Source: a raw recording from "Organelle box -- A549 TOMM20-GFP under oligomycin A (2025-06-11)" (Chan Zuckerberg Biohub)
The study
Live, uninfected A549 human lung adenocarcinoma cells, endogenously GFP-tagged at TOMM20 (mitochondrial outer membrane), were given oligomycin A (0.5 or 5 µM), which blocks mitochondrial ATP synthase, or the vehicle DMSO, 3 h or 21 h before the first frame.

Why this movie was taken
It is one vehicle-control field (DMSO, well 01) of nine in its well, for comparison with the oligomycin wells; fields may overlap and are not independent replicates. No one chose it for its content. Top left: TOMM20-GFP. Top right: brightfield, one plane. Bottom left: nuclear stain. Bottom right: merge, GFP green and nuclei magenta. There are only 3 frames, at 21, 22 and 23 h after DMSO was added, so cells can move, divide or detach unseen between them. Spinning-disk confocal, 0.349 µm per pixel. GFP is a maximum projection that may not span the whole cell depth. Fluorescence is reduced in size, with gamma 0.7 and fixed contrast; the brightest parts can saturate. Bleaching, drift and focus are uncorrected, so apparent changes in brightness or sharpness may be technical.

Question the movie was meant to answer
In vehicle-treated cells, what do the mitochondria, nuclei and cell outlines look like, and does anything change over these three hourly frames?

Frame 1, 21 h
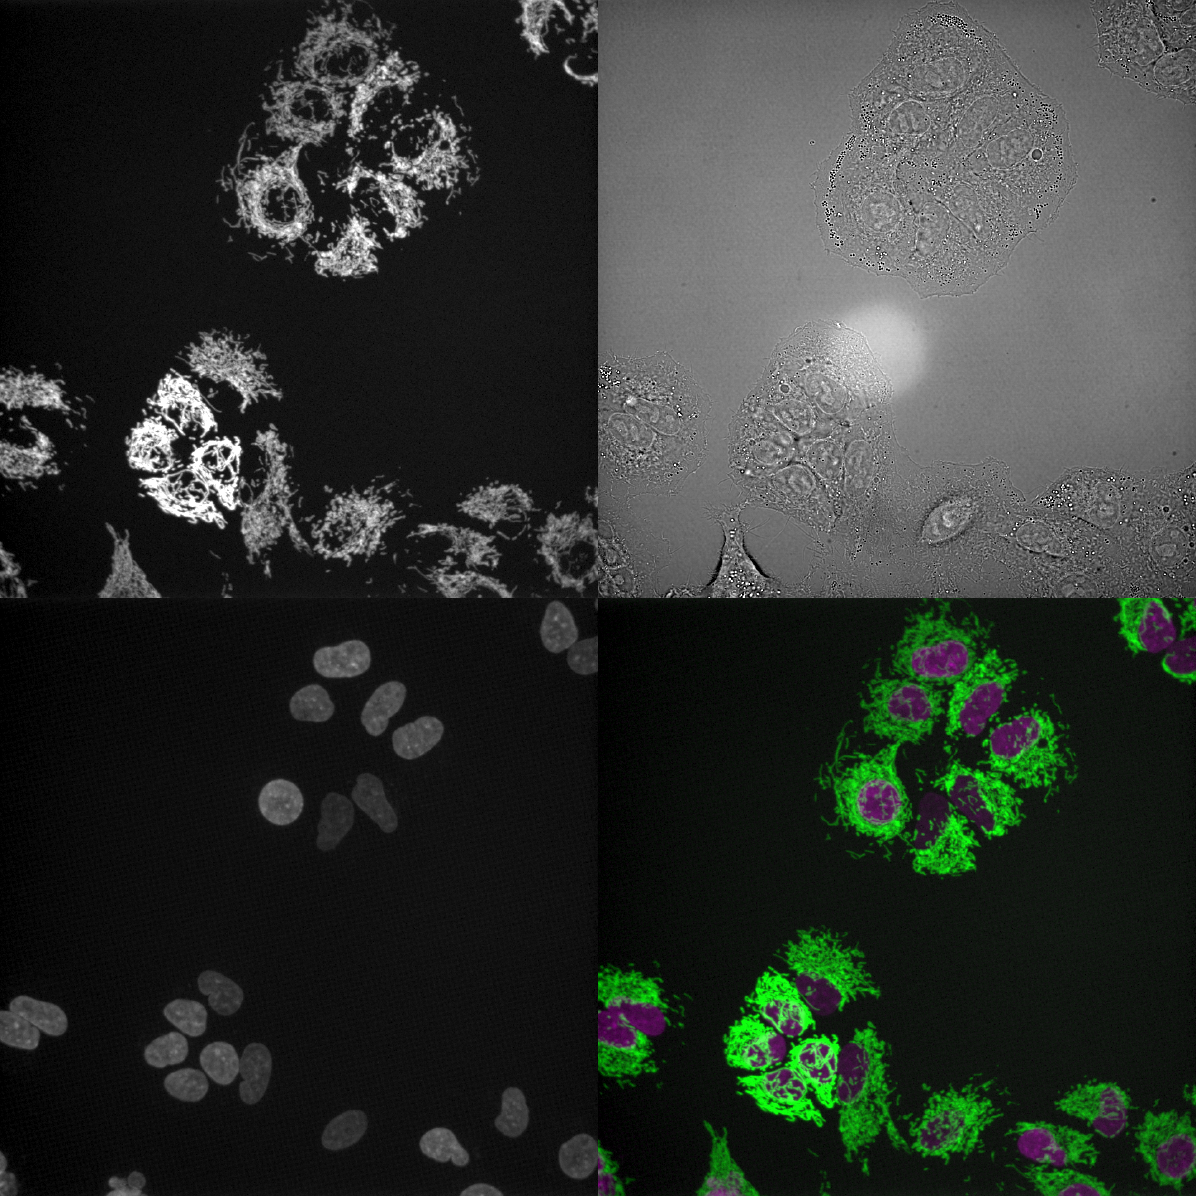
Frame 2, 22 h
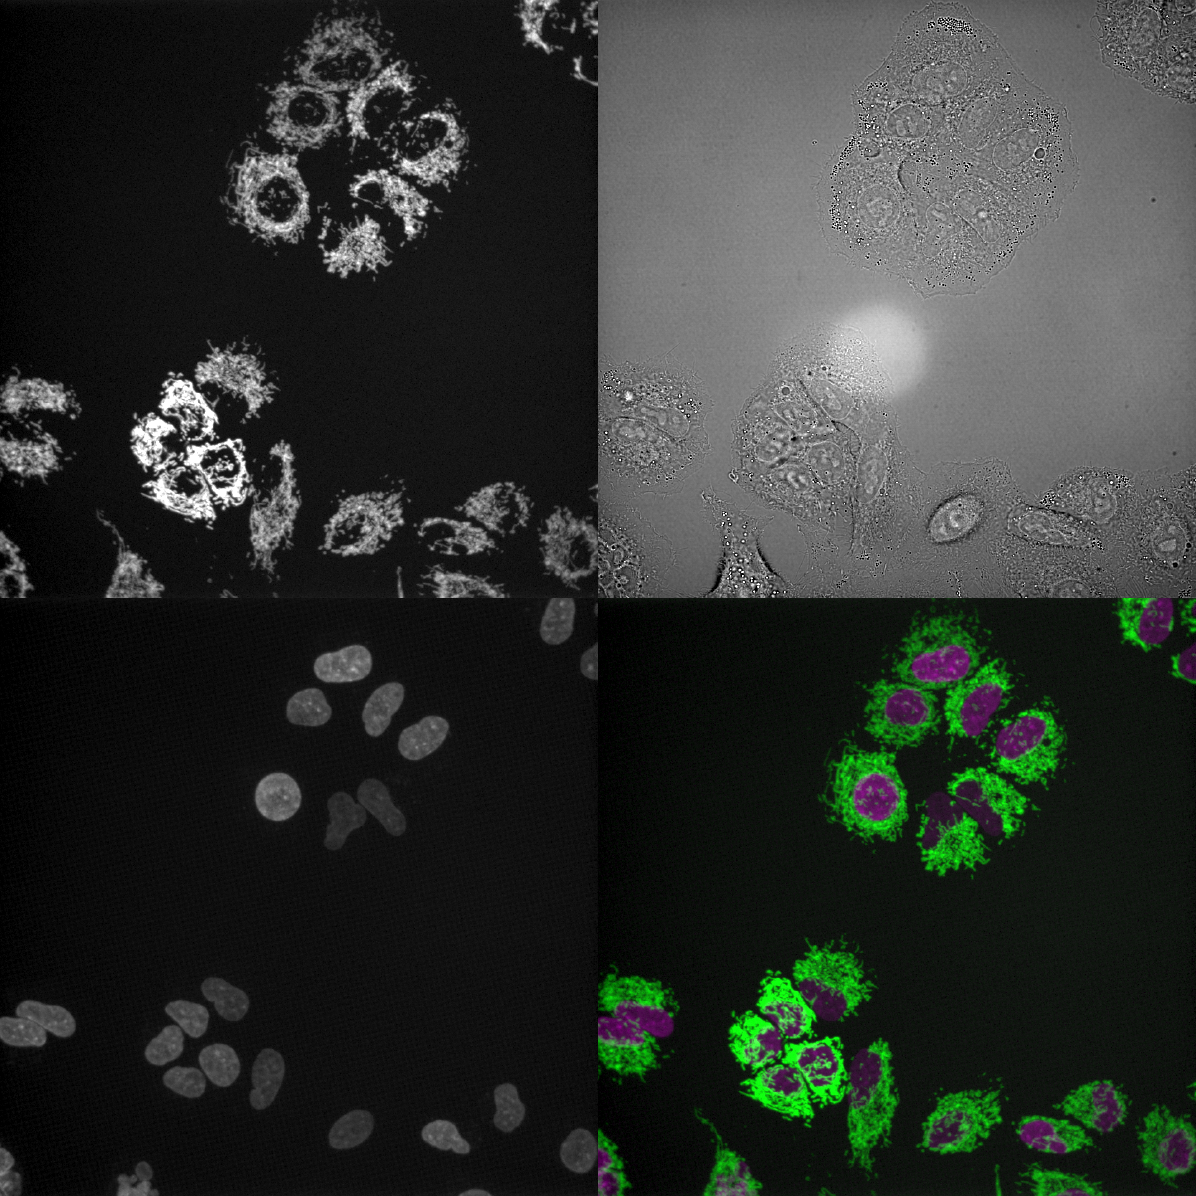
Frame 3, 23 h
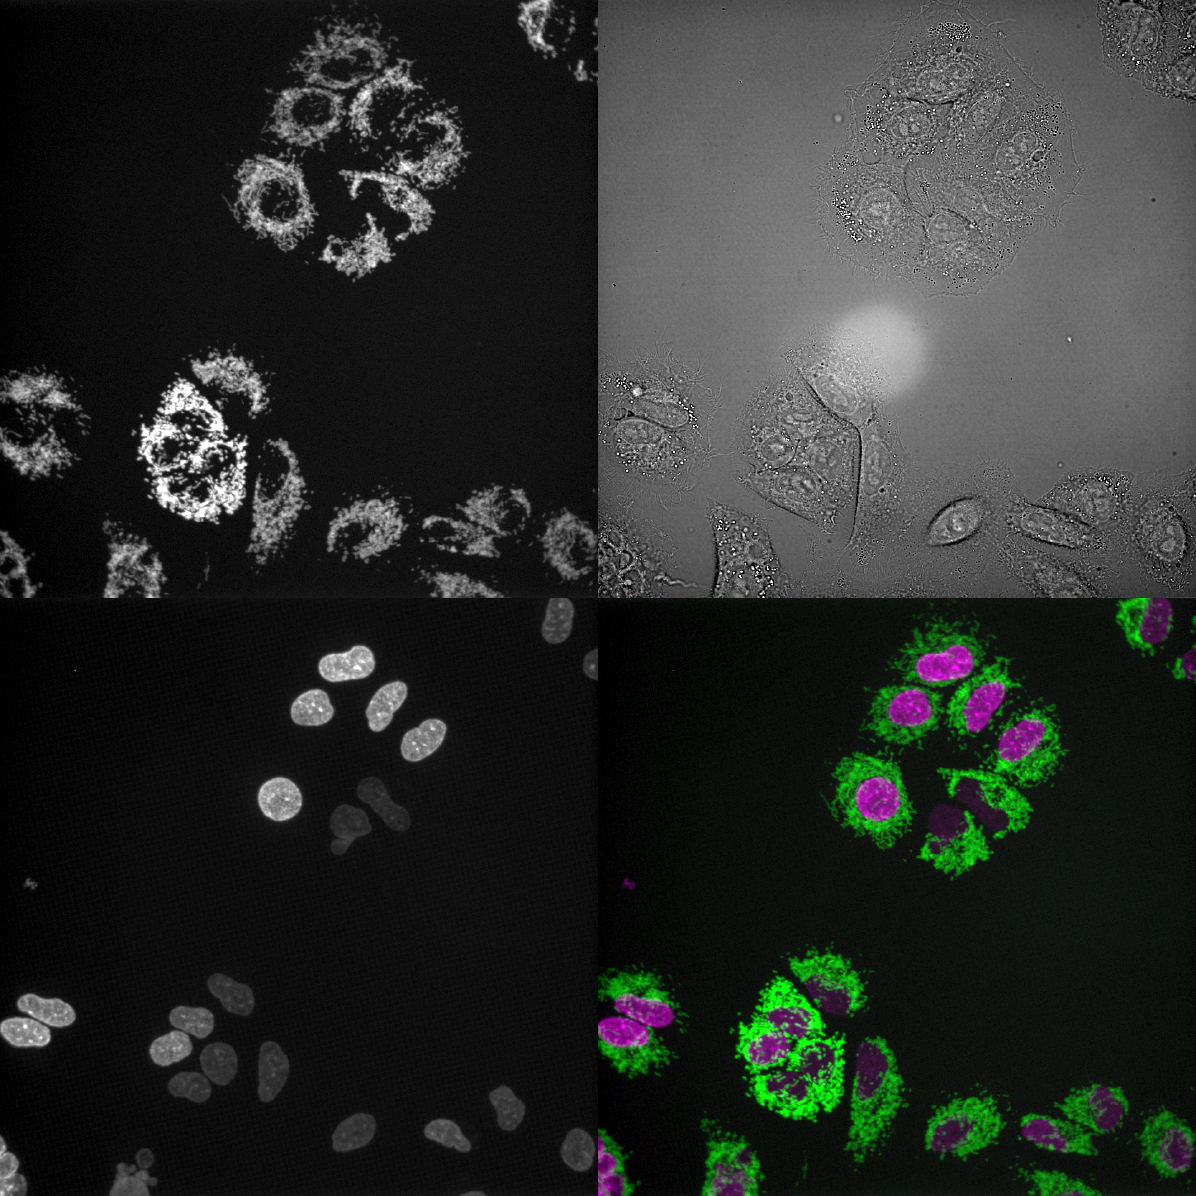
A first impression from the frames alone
Nuclear stain jumps in some cells and not in touching neighbours, in an almost two-state pattern. Seen: between 22 and 23 h five upper-island nuclei and the left-edge pair brighten strongly, while two touching upper-island nuclei, already the dimmest there at 21 h, stay dim. In the bright-TOMM20 group two nuclei rise and two fall, side by side. Sharp contrasts between neighbours argue against an illumination gradient or global focus change. Established: live DNA dyes can be exported by transporters such as ABCG2, and expression can vary between sister cells. Inference: efflux or membrane permeability may have diverged in about an hour, with low-stain cells holding a stable export state. The stain is unnamed, so this is a guess.

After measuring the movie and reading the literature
Some nuclei abruptly gain stain beside unchanged neighbours
In 72 of 131 followed nuclei, across six movies with and without drug, the nuclear stain jumped at least 1.5-fold within an hour while some neighbours stayed dim, probably because stressed cells stopped keeping the dye out, though neither the cause nor the mechanism was tested.

First, what is missing. No unimaged field, dye-free field, viability stain, transporter inhibitor or raw stack is available, so the cause and the mechanism are untested.

The observation stands. A permeant dye in a live nucleus reflects entry, export and DNA binding. In this vehicle field 0 of 16 whole nuclei rose more than 1.5-fold from 21 to 22 h, and 6 of 16 did from 22 to 23 h (1.77-2.71x), while the two dim nuclei of the same island did not (0.82, 1.10). In the bright-TOMM20 group two rose and two fell; the lower row did not change clearly. Their integrals nearly doubled, more than area change allows.

It repeats in all five other movies opened: 72 of 131 nuclei in wells 01-04, in DMSO and both oligomycin doses. Pooled intensities go from one mode to two. Oligomycin is therefore not required.

Could processing make it? The nuclear channel's z-handling is not stated. Switchers' edges sharpen more than still cells' (1.15 vs 1.02), so focus or projection adds something. It hardly explains two- to three-fold differences between neighbours. Position explains 26-63% of variance, so uneven light dose remains possible.

My reading is loss of dye exclusion in stressed cells. Bright nuclei increase with frame number in every well; wells 02-04 retract visibly. Nuclear area dropped below 0.9 in the last interval in 19/24 early and 34/46 late switchers, against 9/36 never-switchers. TOMM20-GFP falls more in switchers when pooled, but not in the main movie (0.90 vs 0.89).

Several results go against a stronger claim. Early switchers brightened without shrinking (0/22) and shrank next, but late switchers shrank in the same hour and by more, so order is unproved. In well 01, 14 of 14 dim nuclei stayed dim, as the first reader supposed; in wells 02 and 04 only 2 of 13 did. DMSO well 04 at 5 h looks worse than DMSO well 01 at 23 h, which frame number alone cannot explain. Neighbour clustering is significant in only three of six movies. Hoechst was tolerated for 6 h in neurons (PMC3599614).

The record has no paper and names no dye. Cervical cancer cells admit Hoechst 33258 within 20 minutes without PI entry after Ca2+/KCa3.1 activation (PMC7948979), and A549 contains a dynamic Hoechst-excluding subpopulation (PMC5113006). What is left as new is only the hourly jump in followed, unstimulated A549 cells beside unchanged neighbours. It is a new case of a known kind, and mainly a warning about stress in control wells.

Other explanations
1) Regulated divergence of efflux (ABCG2/P-gp) in healthy cells: about 15%. For: A549 has a dynamic Hoechst-excluding subpopulation (PMC5113006); 14/14 dim nuclei in well 01 stay dim; two bright-group nuclei fall. Against: 72 of 131 rise but only 3 of 131 fall >25%, rise grows with frame number, switching goes with shrinkage; in wells 02 and 04 only 2 of 13 initially dim nuclei stay below 150. 2) Membrane rupture: about 8%. Main-movie switchers still look spread, but there is no viability dye. 3) Chromatin compaction or changed dye fluorescence: about 10%. Early switchers brighten with area 0.99, against simple compaction; late switchers in wells 03 and 04 shrink to 0.75 and 0.51 as they brighten, so compaction can contribute there; fluorescence yield is untested. 4) Focus, z-range, projection or illumination: about 7% as the whole cause, likely a minor part. Neighbours differing 2-3-fold argue against it; sharper edges in switchers, brightfield focus change and position-dependence (quadratic surface explains 26-63%) argue for a part. 5) Oligomycin: not required, as DMSO wells show it. 6) DNA replication: cannot double many nuclei at once in an hour (established).

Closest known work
Nearest: PMC7948979 (opened, start of paper): in cervical cancer cells nuclear Hoechst 33258 rises within 20 min in a large fraction of PI-negative cells through Ca2+/KCa3.1. Same: fast, partial-population uptake. Differs: applied agonist, known dye, other cells. PMC5113006 (opened, passages): A549 Hoechst 33342 side population of about 18-20%, tied to ABCG2 and dynamic over days. Differs: flow snapshots, no hourly jump in followed cells. PMC3599614 (opened, passages): Hoechst tolerated by neurons to 6 h, which speaks against dye toxicity alone. PMC11468280 (opened, passages): phototoxicity not excluded at high magnification. PMC11853634 (opened, passages): light exposure of dyed fibroblasts alters mitochondria. PMC2247179, PMC1971566 (not opened): low Hoechst uptake in drug-resistant cells. Left as new: only the hourly within-cell jump beside unchanged neighbours in unstimulated A549.

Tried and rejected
Claim that brightening generally precedes shrinkage: withdrawn after a check (late switchers shrink in the same hour, and shrinkage is concentrated in the last interval). Claim that a stable dim state does not exist: narrowed; 14/14 dim nuclei in well 01 stay dim, 2/13 in wells 02 and 04. Global gain change: rejected (still nuclei and background flat). Drug requirement: rejected. Neighbour co-switching: nearest-neighbour test p=0.007, 0.002, 0.014 in three movies but 0.52, 0.36, 0.08 in three, and a spatial gradient could produce it. Initial stain as predictor: inconsistent (rho 0.48, 0.17, 0.08, -0.61, -0.39, 0.74). Field overlap as an independent repeat: no reliable registration. Fragmentation metric flat and uninformative; punctate networks are by eye only. Fixed-threshold area inflates brightened nuclei, so half-maximum area was used.

